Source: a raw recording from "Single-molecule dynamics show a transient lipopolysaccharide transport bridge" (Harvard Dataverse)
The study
The authors label one subunit at a time (LptA, B, C, D or E) of the machine that carries lipopolysaccharide (LPS) from the inner to the outer membrane, and film single molecules in bacteria (inferred to be live Escherichia coli). Other recordings test altered LptC, an LptC-LptA fusion or LpxC inhibition, with controls.

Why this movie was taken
It is one of many tracking recordings made to measure how each subunit moves; here, LptA in untreated cells. Yellow to white is labelled LptA, the periplasmic subunit (tag and dye unknown). Blue is cell bodies from one inverted phase-contrast still taken about 27 s earlier and repeated in every frame, so it cannot show change and may be slightly offset. TIRF lights only the cell side next to the coverslip. 150 frames, 0.10 s apart, 0 to 15.2 s, are the start of a 51 s recording. The crop is 30.7 µm wide, 0.080 µm per pixel, smoothed, background-subtracted, with fixed contrast and no bleach or drift correction. No stimulus is recorded. Spots can vanish by bleaching, blinking or leaving the lit zone; some may be dye on the glass.

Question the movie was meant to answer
Where are the LptA spots relative to the cells, and how does each behave over time in position and brightness?

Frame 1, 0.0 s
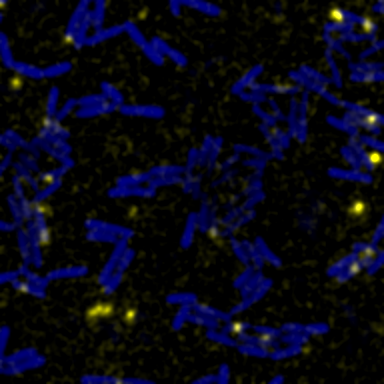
These rods, inferred to be *E. coli*, carry lipopolysaccharide (LPS) on the outer face of their outer membrane and must move it there from the inner membrane, where it is made. From other work, LptB2FG uses ATP to extract LPS and pass it to LptC. LptA, with a fold matching those of LptC and the periplasmic part of LptD, then joins the two membranes as a bridge, along which LPS slides to the LptD-LptE translocon.

Tracking labelled LptA probes how long such bridges hold. LptA free in the periplasm should diffuse fast enough to blur within 0.1 s, whereas LptA held at both ends should stay as a compact, slow spot.

At the start, only a minority of cells show distinct LptA spots, usually one or two, so detected label is sparse. Compact spots lie on or beside packed cells, including the lower chain, while an elongated patch along one cell in the left cluster could be a moving molecule or several neighbours. Some of the brightest signals, including the clump below the bent pair of cells, lie on bare glass and are probably stuck dye or debris, so brightness alone does not identify LptA in a bridge. One frame cannot separate bound from mobile molecules.

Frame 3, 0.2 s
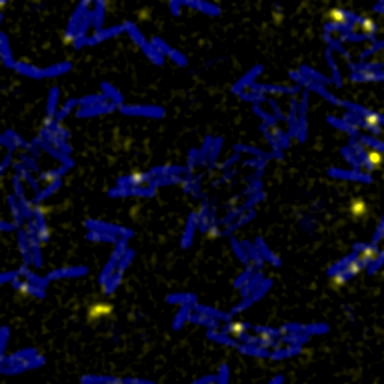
Several LptA molecules hold their places across three exposures, as expected if they are docked in the Lpt machine rather than free. The spots at the near end of the lower chain and in the right-hand cell clusters move little, whereas a freely diffusing periplasmic protein would probably cover about a micrometre in 0.2 s. This is still short, and dye stuck to the glass beside a cell would look the same.

Other signals turn over quickly. A compact spot appears by 0.1 s at the outer end of the lower right cluster and stays, and another appears at 0.2 s on the paired cells left of centre. Each could be mobile LptA being captured, a dye recovering from a blink, or a molecule entering the lit zone. The elongated haze on one upper cell is gone by 0.1 s, perhaps a mobile LptA. Two spots on bare glass also vanish, so disappearance alone cannot be read as LptA unbinding.

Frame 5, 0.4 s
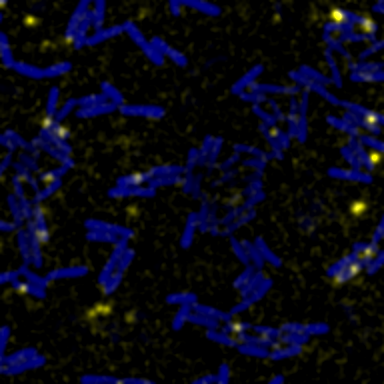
Several LptA molecules keep their places, as docked ones would, while others come into view. The compact spots on the paired cells left of centre and at the near end of the lower chain keep their places through 0.4 s, even as the chain spot dims. Staying put while dimming fits LptA held in an Lpt bridge, with its dye fluctuating or its depth in the lit zone changing, better than free LptA, which would probably move away within one exposure. A spot on bare glass near the right edge stays just as still, so steadiness alone does not prove docking.

At the top of the left cluster, a spot appears at 0.3 s and brightens in place by 0.4 s, while a faint neighbour also brightens. These could be mobile LptA captured by LptC or LptD, or dyes recovering from a dark state.

The spot at the outer end of the lower right cluster, described as staying, has now faded to haze, so it may have been released or dimmed. The clump on bare glass dims over the same interval, and a bright spot appears on empty glass, so neither loss nor arrival is specific to LptA binding.

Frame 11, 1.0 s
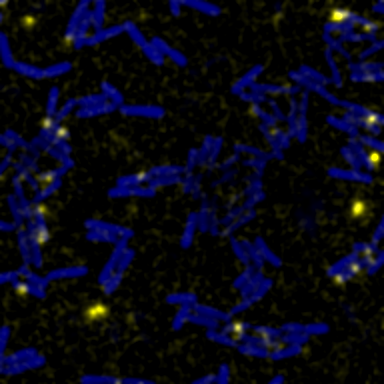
LptA now shows two behaviours side by side: long holding and short-range movement. The pair at the top of the left cluster, the near-end spot of the lower chain and those in the right-hand clusters have kept their places for six more exposures, as expected of LptA held in a bridge. On the paired cells left of centre, the LptA spot stays put until 0.7 s, blurs at 0.8 s, then reappears dimmer, roughly 0.3 to 0.4 µm along the cell. It may have let go and been recaptured, or the whole membrane complex may have drifted; a second molecule lighting up is also possible.

The spot at the outer end of the lower right cluster fades and returns at the same site, so its earlier loss was probably dimming rather than release. The bare-glass clump also brightens and fades, so brightness still says little about binding. Shifting haze in the central cluster, briefly compact at 0.7 s, could be mobile LptA or unfocused dye.

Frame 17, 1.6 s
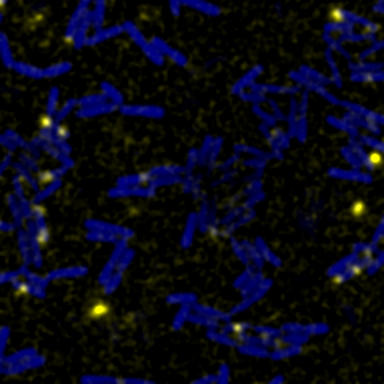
Most held LptA signals stay in place, but one ends abruptly. In the upper of the two clusters at the right edge, a compact spot present at 1.0 s is gone by 1.1 s, leaves only faint haze, and has not returned by 1.6 s. Release of LptA into the periplasm could do this, since the freed molecule would blur away within one exposure, but single-step bleaching or a long dark state would look the same. Its bright neighbour holds its place throughout.

On the paired cells left of centre, LptA stays close to its new site for the whole 0.6 s, dimming only at the end. This weakens continuous drift of the complex and fits recapture at a second site, or a different molecule lighting up there.

The pair in the left cluster and the near-end spot of the lower chain persist, probably still in bridges. The upper member of that pair brightens by more than half at 1.3 s without leaving its site, perhaps because a second labelled LptA joins it or because its dye fluctuates. A faint spot at the lower edge of the central cluster at 1.6 s is too brief to call captured LptA.

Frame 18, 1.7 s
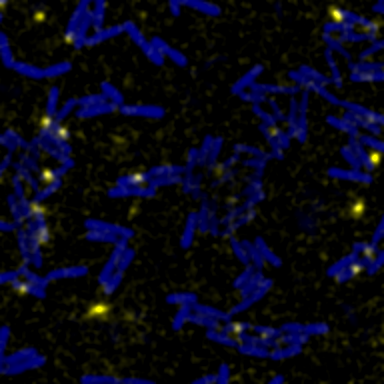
On the paired cells left of centre, LptA appears back where it was first held. The weak spot at 1.6 s is replaced within one exposure by a brighter, compact one about 0.5 µm along the cell, toward the pair's free end and within about 0.05 µm of the site occupied from 0.2 to 0.7 s. A bridge anchored in both membranes would probably creep, not cover this distance in 0.1 s: in other work, outer-membrane proteins are confined while inner-membrane proteins roam until they connect to them [PMC5852019]. The return fits LptA letting go, diffusing briefly and being caught again by the same partner assembly. Two molecules fixed about 0.4 µm apart, with dyes lighting in turn, would look the same, and sites this close would blend if lit together.

In the left cluster, the LptA spot below the upper pair sharpens and brightens almost in place, perhaps because the molecule is held more steadily or a second joins it, though a spot on bare glass brightens too. The upper pair and the near-end spot of the lower chain stay put, as held LptA would. The faint spot at the central cluster's lower edge is already gone, so it shows no lasting capture.

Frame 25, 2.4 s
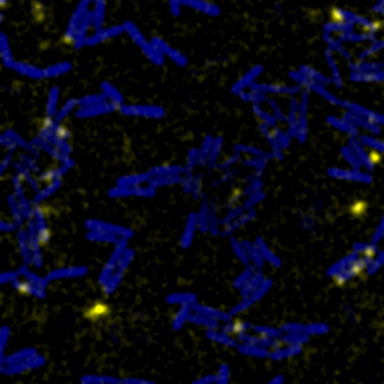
On the paired cells left of centre, LptA probably lets go of its latest site and escapes into the periplasm. The compact spot holds through 1.8 s, dims in place at 1.9 s, spreads at 2.0 s into a haze about a micrometre long along the cell, leaves a weak spot about 0.4 µm away at 2.1 s, and is absent from 2.2 s. Bleaching in place would not spread the signal, so the smear favours a mobile LptA over simple dye loss and lends some support to the earlier release-and-recapture reading. The final loss could still be bleaching, fast diffusion or exit from the lit zone.

In the left cluster, the LptA spot below the upper pair stays at about twice its earlier brightness until 2.1 s, then drops back to that earlier level by 2.2 s and remains lit, without smearing. A second labelled LptA sharing the site and then bleaching or leaving would do this, as would dye fluctuation; the first molecule need not have been released. The near-end spot of the lower chain stays held. At the outer end of the lower right cluster, a spot returns to the same site by 2.3 s, again suggesting blinking or repeated docking there.

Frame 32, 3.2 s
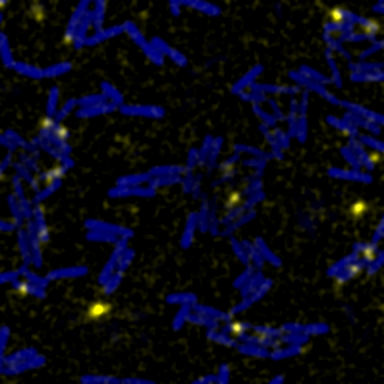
In the central cluster, an LptA signal becomes well confined, probably as a mobile molecule is caught into an Lpt bridge. Haze at 2.6 and 2.7 s gives way to a weak spot that sharpens and brightens through 3.1 and 3.2 s at nearly the same site. A dye recovering or moving deeper into the lit zone would look similar, and cells are poorly outlined there, so dye on glass is also possible. A second spot, about 2.4 µm away, gathers by 2.9 s, shifts about 0.6 µm by 3.2 s and dims, more like LptA still moving than lasting capture.

In the lower right cluster, signal fills the gap between the middle and outer-end spots at 3.0 s, then both are compact at 3.1 s and dim at 3.2 s. LptA may have moved between the two sites, or their dyes may simply fluctuate.

The near-end spot of the lower chain stays put and sharpens, extending its hold to 3.2 s. On the paired cells left of centre, signal returns for one exposure at 2.8 s, centred within about 0.1 µm of the vacated site, and is gone by 2.9 s, too brief to tell a short re-docking from a blink.

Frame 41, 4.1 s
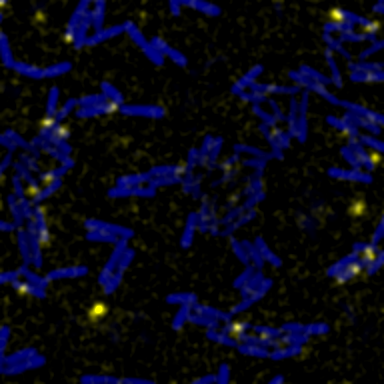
LptA keeps fixed positions in several cells, but the probable capture in the central cluster did not last. The signal there is already weaker at 3.3 s and by 3.7 s is a faint haze, so calling it confined in a bridge was premature; a brief encounter, blinking or a depth change fits as well. The fainter signal about 2.4 µm away has instead settled, keeping its site through 4.1 s.

In the left cluster, the elongated signal below the upper pair resolves at 3.3 s into the spot held there since the start, as a second signal about 0.8 µm along disappears. Farther off, haze at 3.7 s is gone at 3.8 s, and a compact spot is lit by 3.9 s some 0.8 µm from the haze and 1.5 µm from the held spot. A mobile LptA being caught would give this order. Both spots stay lit to 4.1 s, so at least two labelled molecules are probably present.

In the left part of the upper right-edge cluster, a new spot gathers from about 3.2 s and keeps its place to 4.1 s, through docking or dye recovery. The near-end spot of the lower chain holds, consistent with a bridge lasting seconds, though stuck dye remains possible. In the lower right cluster the spots flicker at fixed sites, which favours dye fluctuation over the exchange suggested earlier. A new spot on a cell above the left cluster, seen only at 4.1 s, is too recent to interpret.

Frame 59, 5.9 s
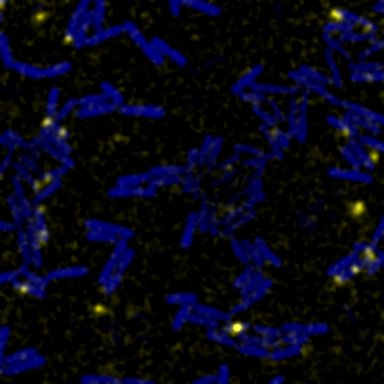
On the paired cells left of centre, LptA is held briefly, then moves along the cell and is lost. Weak, shifting signal from 4.6 s settles into a compact spot at one site from 4.9 to 5.1 s; at 5.2 s signal stretches along the cell, at 5.3 s it is diffuse about 1.2 µm closer to the pair's free end, and it is gone by 5.4 s. The stretched exposure between the two places is what one molecule released into the periplasm would leave, although two dyes lighting in turn remain possible.

In the left cluster, the two neighbouring sites stay lit together through 5.4 s, strengthening the case for separate molecules. From 5.5 s one is weaker and about 0.4 µm nearer its partner, where it stays to 5.9 s. LptA shifting to a nearby site, or its loss beside a dimmer molecule, could explain this.

The upper pair and the chain's near-end spot persist, the latter's hold now reaching 5.9 s, and the spot gained near the right edge also keeps its place. The signal above the left cluster is gone by 4.4 s, so it was transient. The bare-glass clump also dims strongly by 4.7 s, showing that signal loss needs no LptA unbinding.

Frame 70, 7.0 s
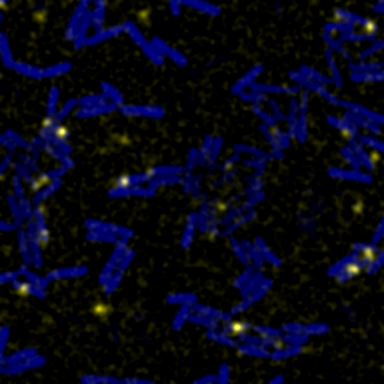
On the paired cells left of centre, a mobile LptA is probably caught again, this time nearer the free end. Haze spreads over roughly 2 µm along the cells at 6.5 s and condenses into a bright, compact spot by 6.6 s. That order is what diffusion through the periplasm followed by docking would give, whereas a dye recovering in place would not explain the haze. The spot dims at 6.8 s and recovers at nearly the same site by 6.9 s. A weaker signal about 2.2 µm away is lit with it from 6.8 s, probably a second molecule.

Two long holds end. A spot at a cell end above the left cluster, lit at one place since the start, is lost between 5.9 and 6.1 s, and the outer-end spot in the topmost cluster, held for 6.2 s, is lost by 6.3 s. Release would do this, but a spot on bare glass drops by more than half between 5.9 and 6.1 s, so bleaching fits equally. In the topmost cluster another spot, about 2.8 µm away, brightens by 6.8 s; it was already faintly lit at 5.9 s, so independent dyes or molecules are as likely as transfer.

The chain's near-end LptA dims sharply at 6.5 s and recovers in place by 6.6 s, so a brief dimming need not mean release.

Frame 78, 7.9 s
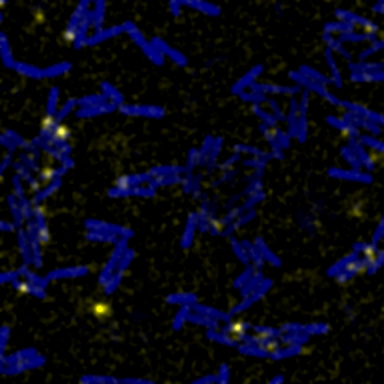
On the paired cells left of centre, at least two labelled LptA molecules are probably present, which supports the earlier suspicion of a second one. The signal about 2.2 µm from the free-end spot, weak since 6.8 s, strengthens while that spot is still lit, and both are compact at 7.3 and 7.4 s, so a single molecule hopping between sites cannot explain them. The second site is bright to 7.5 s, weak at 7.7 s and gone by 7.8 s, through release or dye loss. The free-end LptA blurs at 7.5 s, tightens at 7.8 s and is diffuse again by 7.9 s, probably loosely or intermittently held.

In the left cluster, LptA leaves a site it had kept since the start. The spot below the upper pair shifts and dims at 7.0 and 7.1 s, then is compact from 7.2 to 7.9 s about 0.4 µm from its old place, as release and nearby recapture would give, although a neighbouring dye switching on remains possible.

The chain's near-end LptA and the upper pair keep their sites. At the cell end above the left cluster, dark since 6.1 s, a spot lights again at 7.9 s about 0.3 µm from the one lost there. That offset exceeds the scatter of a fixed spot, so a new capture or another molecule fits better than the same dye blinking.

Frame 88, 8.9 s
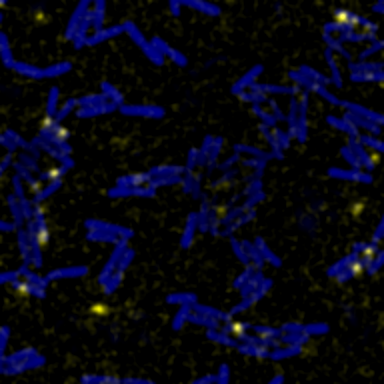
In the topmost cluster near the right edge, LptA appears mobile, then becomes confined near a cell's outer end. Signal stretches along that cell at 8.2 s, gathers near the outer end at 8.4 s, spreads again through 8.8 s, and is bright and compact by 8.9 s. Periplasmic diffusion ending in capture would give this order; a weaker neighbouring spot suggests a second molecule, so independent dyes could also contribute.

In the left cluster, the spot below the upper pair smears at 8.1 s and is compact again from 8.2 s about 0.5 µm farther along, its second such step, as one LptA changing partners would look.

In the lower right cluster, a second signal appears beside the inner spot at 8.1 s. It lies about 1.2 µm away by 8.4 s and roughly 1.6 µm by 8.9 s while the inner spot stays put. This weakens the earlier preference for fixed-site flicker alone: one LptA may be moving between brief encounters.

Near the right edge, the spot gained at about 3.2 s is lost between 8.6 and 8.7 s without smearing, ending a hold of about 5.5 s by release or bleaching. On the paired cells, the free-end spot is gone by 8.1 s and the second site lights briefly at 8.0 and 8.2 s. The cell-end spot above the left cluster lasts to 8.3 s, while the chain's near-end LptA persists.

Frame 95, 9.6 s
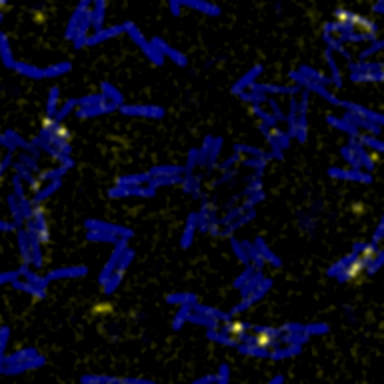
One long LptA hold ends on a small cell group at the lower left as another signal forms on the lower chain. The lower-left spot had kept its place and brightness since the start; it is steady at 9.3 s, halved at 9.4 s and gone by 9.5 s without smearing. Release or single-step bleaching would look the same, so its hold of at least 9.3 s is only a minimum.

On the lower chain, weak, elongated haze about 2.3 µm along from the near-end spot lingers from 8.9 s, tightens slightly at 9.5 s, and is bright and compact by 9.6 s. Mobile LptA docking would do this, as would a dye recovering; the near-end LptA stays lit, so it did not jump there.

In the topmost cluster, a held and a mobile LptA probably share one cell: the outer-end spot persists, while a neighbour is compact at 9.1 s, bright but stretched at 9.2 s, compact again at 9.3 and 9.5 s, then smears along the cell by 9.6 s. This strengthens the case for two molecules.

In the lower right cluster, one spot brightens and shifts about 0.3 µm at 9.2 s, then stretches, perhaps as LptA loosens or a second molecule joins; its partner keeps its place. In the left cluster, the spot below the upper pair slides roughly 0.4 µm farther while dimming at 9.3 and 9.4 s and is lost by 9.5 s, more like LptA leaving than bleaching in place; the pair holds.

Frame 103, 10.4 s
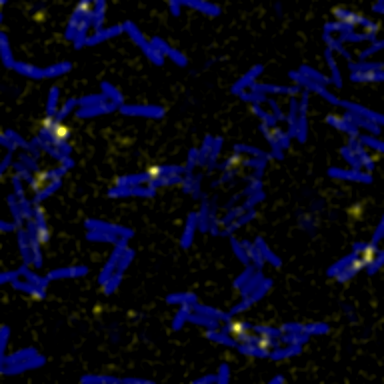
On the paired cells left of centre, LptA probably docks again, at a site toward the inner end of the upper cell. Faint haze lies along the cells at 9.9 and 10.0 s, a weak spot gathers at 10.1 s, and it is bright from 10.2 s and compact at 10.3 and 10.4 s. This site is within about 0.2 µm of the one lit at 7.3 to 7.5 s, so LptA may have come back to the same partner assembly. The haze is weak, and a dye recovering in place would look similar.

In the upper pair of the left cluster, one LptA site about doubles in brightness between 10.1 and 10.3 s without moving. A second labelled LptA may have joined it within the same blurred spot, or the dye may simply fluctuate.

On the lower chain, the second LptA is brightest at 9.6 and 9.7 s, weakens by 9.9 s, but stays a distinct spot that wanders only about 0.3 µm by 10.4 s, as a loosely held molecule would; its near-end neighbour persists. In the topmost cluster, a very bright spot appears at the inner site for 9.8 and 9.9 s only, after haze along the cell, while the outer-end LptA stays lit, so several labelled molecules are probably present. That outer-end LptA is compact at 10.3 s but smeared by 10.4 s, probably loosening from its bridge after about 1.5 s.

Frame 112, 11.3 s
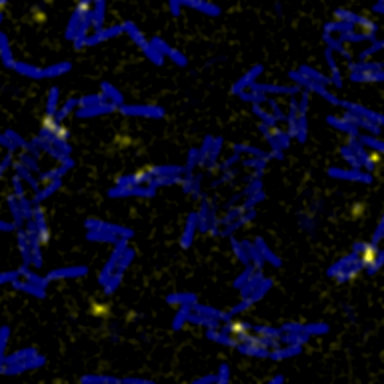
On the paired cells left of centre, LptA changes site and is held again. The compact spot loosens at 10.7 s and becomes two-lobed along the cell at 10.8 s; from 10.9 s a dimmer but compact spot sits about 1.1 µm toward the free end and keeps its place to 11.3 s. A brief release followed by recapture would do this, since a molecule crossing between sites within one exposure lights both. One dye going dark as another lights up would look the same, and weak signal near the old site at 11.3 s keeps a second molecule possible.

In the left cluster, the abruptly brightened LptA site keeps its place, then drops back to its earlier level between 10.8 and 11.0 s and stays lit. This stepwise return fits a second label being lost by bleaching or departure, or dye fluctuation. Of the signals below it, the one held at a single site since 5.5 s and its mobile neighbour are both gone by 11.1 s.

In the lower right cluster, the persistent inner signal is brighter from 10.5 s and its centre lies about 0.3 µm from before, as if a second LptA had docked beside the first. On the lower chain, the second LptA stays distinct to 11.0 s and is haze by 11.3 s while its near-end neighbour persists, again suggesting loose versus long holding. A spot brightening in place beside a right-edge cell could be docked LptA or dye on glass.

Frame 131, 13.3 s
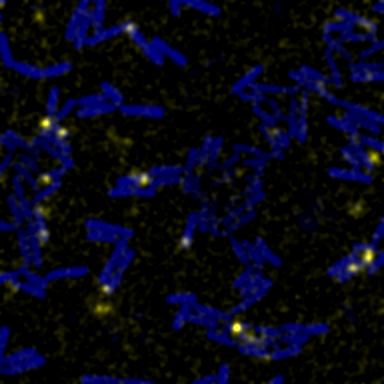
LptA becomes confined at new cell ends, probably docking into Lpt bridges there. At the lower end of the bent pair, a spot switches on within one exposure at 11.7 s and keeps its place and brightness to 13.3 s, a hold of 1.6 s so far, although stuck dye is possible beside the glass-bound clump. On the cell projecting below the central cluster, haze lies along the cell at 12.4 and 12.5 s, 12.6 s is dark, and a compact spot sits at the tip from 12.8 s, about 0.8 µm from the haze. Mobile LptA being caught fits, though another molecule or a recovering dye remains possible. Three or so ends are too few to infer polar preference.

On the paired cells, LptA keeps its site until 11.9 s, a hold of about 1.1 s, blurs at 12.0 s and is gone by 12.1 s. Signal returns as a smear at 12.9 s and is a bright, compact spot by 13.0 s, about 0.5 µm from the old site, as release and later re-docking would look, or another molecule being caught.

In the lower right cluster, the second signal lies about 3, 1.3, then 1.6 µm from the persistent spot, again favouring brief encounters at varied sites. On a cell at the top edge, a spot held since 10.0 s is lost between 12.5 and 12.9 s. The lower chain's near-end LptA remains held throughout.

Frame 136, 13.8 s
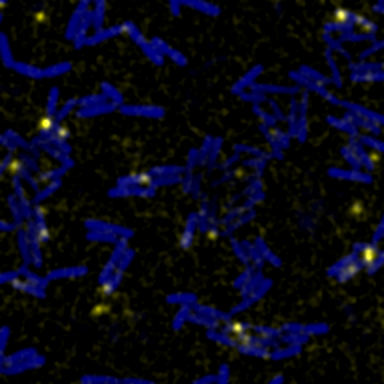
LptA loosens at one recently occupied cell end but stays held at another. On the cell projecting below the central cluster, the tip spot is compact through 13.5 s, then weakens and is a streak along the cell by 13.8 s, as LptA leaving a bridge would look. That hold lasted about a second, whereas the spot at the bent pair's lower end persists, though stuck dye remains possible there.

In the topmost cluster, LptA may cross the cell and dock. A patch toward the inner end at 13.4 s is stretched at 13.5 s, when a spot is also lit about 2.3 µm away at the outer end; by 13.6 s the outer-end spot is bright and the inner patch weaker, and at 13.7 s only the outer end is lit. The outer-end spot is bright again by 13.8 s. Transfer of one molecule fits this order, but both places are lit in two exposures, so two molecules or dyes changing in turn are as likely.

In the left cluster, one LptA site is compact until 13.7 s and only haze by 13.8 s, just as another lights up about 2.7 µm away. They appear to lie on different cells, and LptA cannot cross between periplasms, so this is probably coincidence. The chain's near-end LptA and the upper pair hold.

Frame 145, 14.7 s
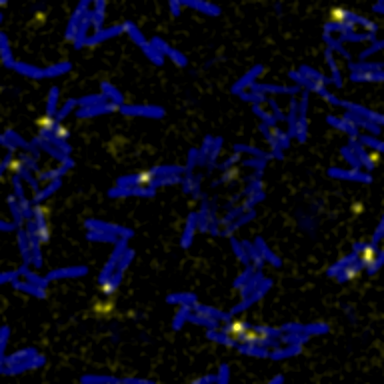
LptA stays held at the lower chain's near end while a second, mobile LptA probably moves alongside it. Signal gathers beside the held spot at 14.3 s, then forms a bright but stretched patch about 1.3 µm away by 14.7 s. Because both sites are lit together, the near-end molecule did not simply jump, and the stretched shape suggests a brief encounter rather than firm docking.

On the cell projecting below the central cluster, the tip streak is gone by 13.9 s and stays absent. Escape of loosened LptA fits, though bleaching could have finished it.

On the paired cells, LptA is firmly held: the spot that formed at 13.0 s stays within about 0.05 µm of one site in nearly every exposure to 14.7 s. The smearing at 14.1, 14.2 and 14.4 s comes from weaker, shifting signal beside it, some 0.6 to 1 µm toward the free end, so a second, mobile LptA probably passes close to the held one.

In the left cluster, the spot that lit at 13.8 s keeps its site to 14.7 s, a hold of about 0.9 s so far. In the topmost cluster, the second site relights by 14.1 s and is lost by 14.4 s, so lasting docking there is not supported. The bent-pair spot keeps its site with only small brightness changes, with stuck dye still possible.

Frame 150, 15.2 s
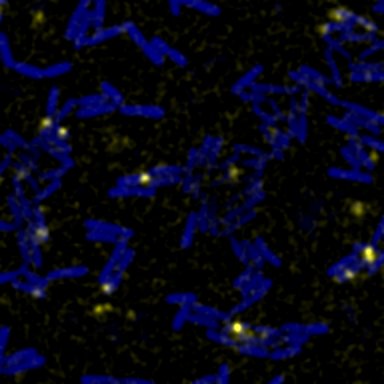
LptA ends this stretch showing the same mix of long holding and brief encounters. In the left cluster, a compact spot loosens to haze by 14.8 s, is almost lost at 14.9 s, then gathers about 1.5 µm away by 15.1 s before fading to haze again. Release, periplasmic diffusion and short recapture would give this order, though crowded cell outlines leave room for a second molecule in a neighbour.

On the lower chain, the stretched patch weakens from 14.8 s and is nearly gone by 15.2 s, supporting a brief encounter. The near-end LptA keeps its site for the full 15.2 s, as a long-lived bridge would, but such constancy also fits stuck dye.

In the topmost cluster, the outer-end LptA is compact until 15.1 s, then spreads and weakens as signal appears about 1.6 µm away, perhaps a molecule escaping. On the paired cells, LptA dims and sharpens again in place, favouring a continued hold or local rebinding.

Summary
LptA links LptC at the inner membrane to LptD at the outer membrane, completing the bridge along which LPS travels. Labelled LptA here mixed long holding with short-range movement, without overall directional change. On the lower chain, one spot kept its site to within about 0.03 µm from 0 to 15.2 s despite a brief dimming at 6.5 s. The upper pair in the left cluster also persisted. Other holds ended abruptly without visible smearing: at 1.1 s near the right edge, by 6.1 s at a cell end above the left cluster, at 8.7 s near the right edge after about 5.5 s, and by 9.5 s at the lower left after at least 9.3 s. Such stability fits LptA held in bridges, but spots on bare glass were nearly as steady and also dropped in steps.

On the paired cells, LptA moved about 0.4 µm by 0.9 s, was back within about 0.05 µm of its first site at 1.7 s, smeared at 2.0 s and vanished by 2.2 s. It condensed from haze at 6.5–6.6 s, and two separated signals at 7.3–7.4 s required at least two labelled molecules. A spot formed at 10.1–10.3 s, changed site at 10.8 s and was held 1.1 µm away to 11.9 s. Another formed from a smear at 12.9–13.0 s and stayed fixed to the end, with weaker mobile signal beside it. These sequences fit release, periplasmic diffusion and recapture, but dye switching could mimic individual steps.

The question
The movie answers it partly. Many LptA-channel spots lie on or beside a minority of cells, at sides and ends, but others sit on bare glass; the offset still limits assignment to individual packed cells. Holding dominates the bright spots: one second later, a spot is still found within 0.16 µm of about 71% of bright spots on or beside cells, against about 1% expected by chance. In comparison recordings from the same dataset the share was 67–79% for LptA, about 91% for outer-membrane LptE and about 25% for inner-membrane LptC. Held LptA therefore behaves more like the outer-membrane partner, as expected if a connection to the confined outer membrane restrains it; in other work, such connections confine inner-membrane proteins too [PMC5852019]. Label density differs between these recordings, so the shares are a guide only. Mobility is best supported at 2.0, 5.2–5.3, 6.5–6.6, 10.7–10.8 and 12.9–13.0 s on the paired cells, and at 8.1 s in the left cluster, where compact signals spread or haze condenses. Fast, blurred LptA is undercounted. Brightness fluctuates even at fixed sites and on glass, so it cannot by itself report binding. The movie does not establish bridge lifetimes, because bleaching, blinking and stuck dye are unresolved and recording continues beyond this excerpt.

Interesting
1. LptA holds range from under a second to at least 15.2 s. Short holds might be attachment to LptC or LptD alone, and long ones complete bridges; LptA held only by LptC should roam as LptC does. Confidence is low to moderate. Test bleaching-corrected dwell times at several frame intervals, with and without LptD depletion, using fixed cells to measure dye loss.

2. On the paired cells, LptA reappears at used sites: within about 0.05 µm at 0.2–0.7 and 1.7–1.9 s, and within about 0.2 µm at 7.3–7.5 and 10.2–10.6 s. LptA may revisit a long-lived partner assembly, but confidence is low because chance or one blinking dye could explain it. Image LptA with labelled LptD or LptB and compare revisits with randomised positions.

3. One upper-pair spot in the left cluster about doubles by 10.3 s and drops back between 10.8 and 11.0 s without moving; a spot below the pair does the same at 1.7–2.1 s. Two LptA molecules may share a bridge or occupy adjacent bridges: LptA oligomerises in vitro, although stable oligomers are not strictly essential [PMC5575297], and the number per bridge is unknown [PMC8727689]. Confidence is low, since a spot on glass also brightened briefly at 1.7–1.8 s. Test with calibrated step counting, two-colour LptA and an oligomerisation-defective mutant.

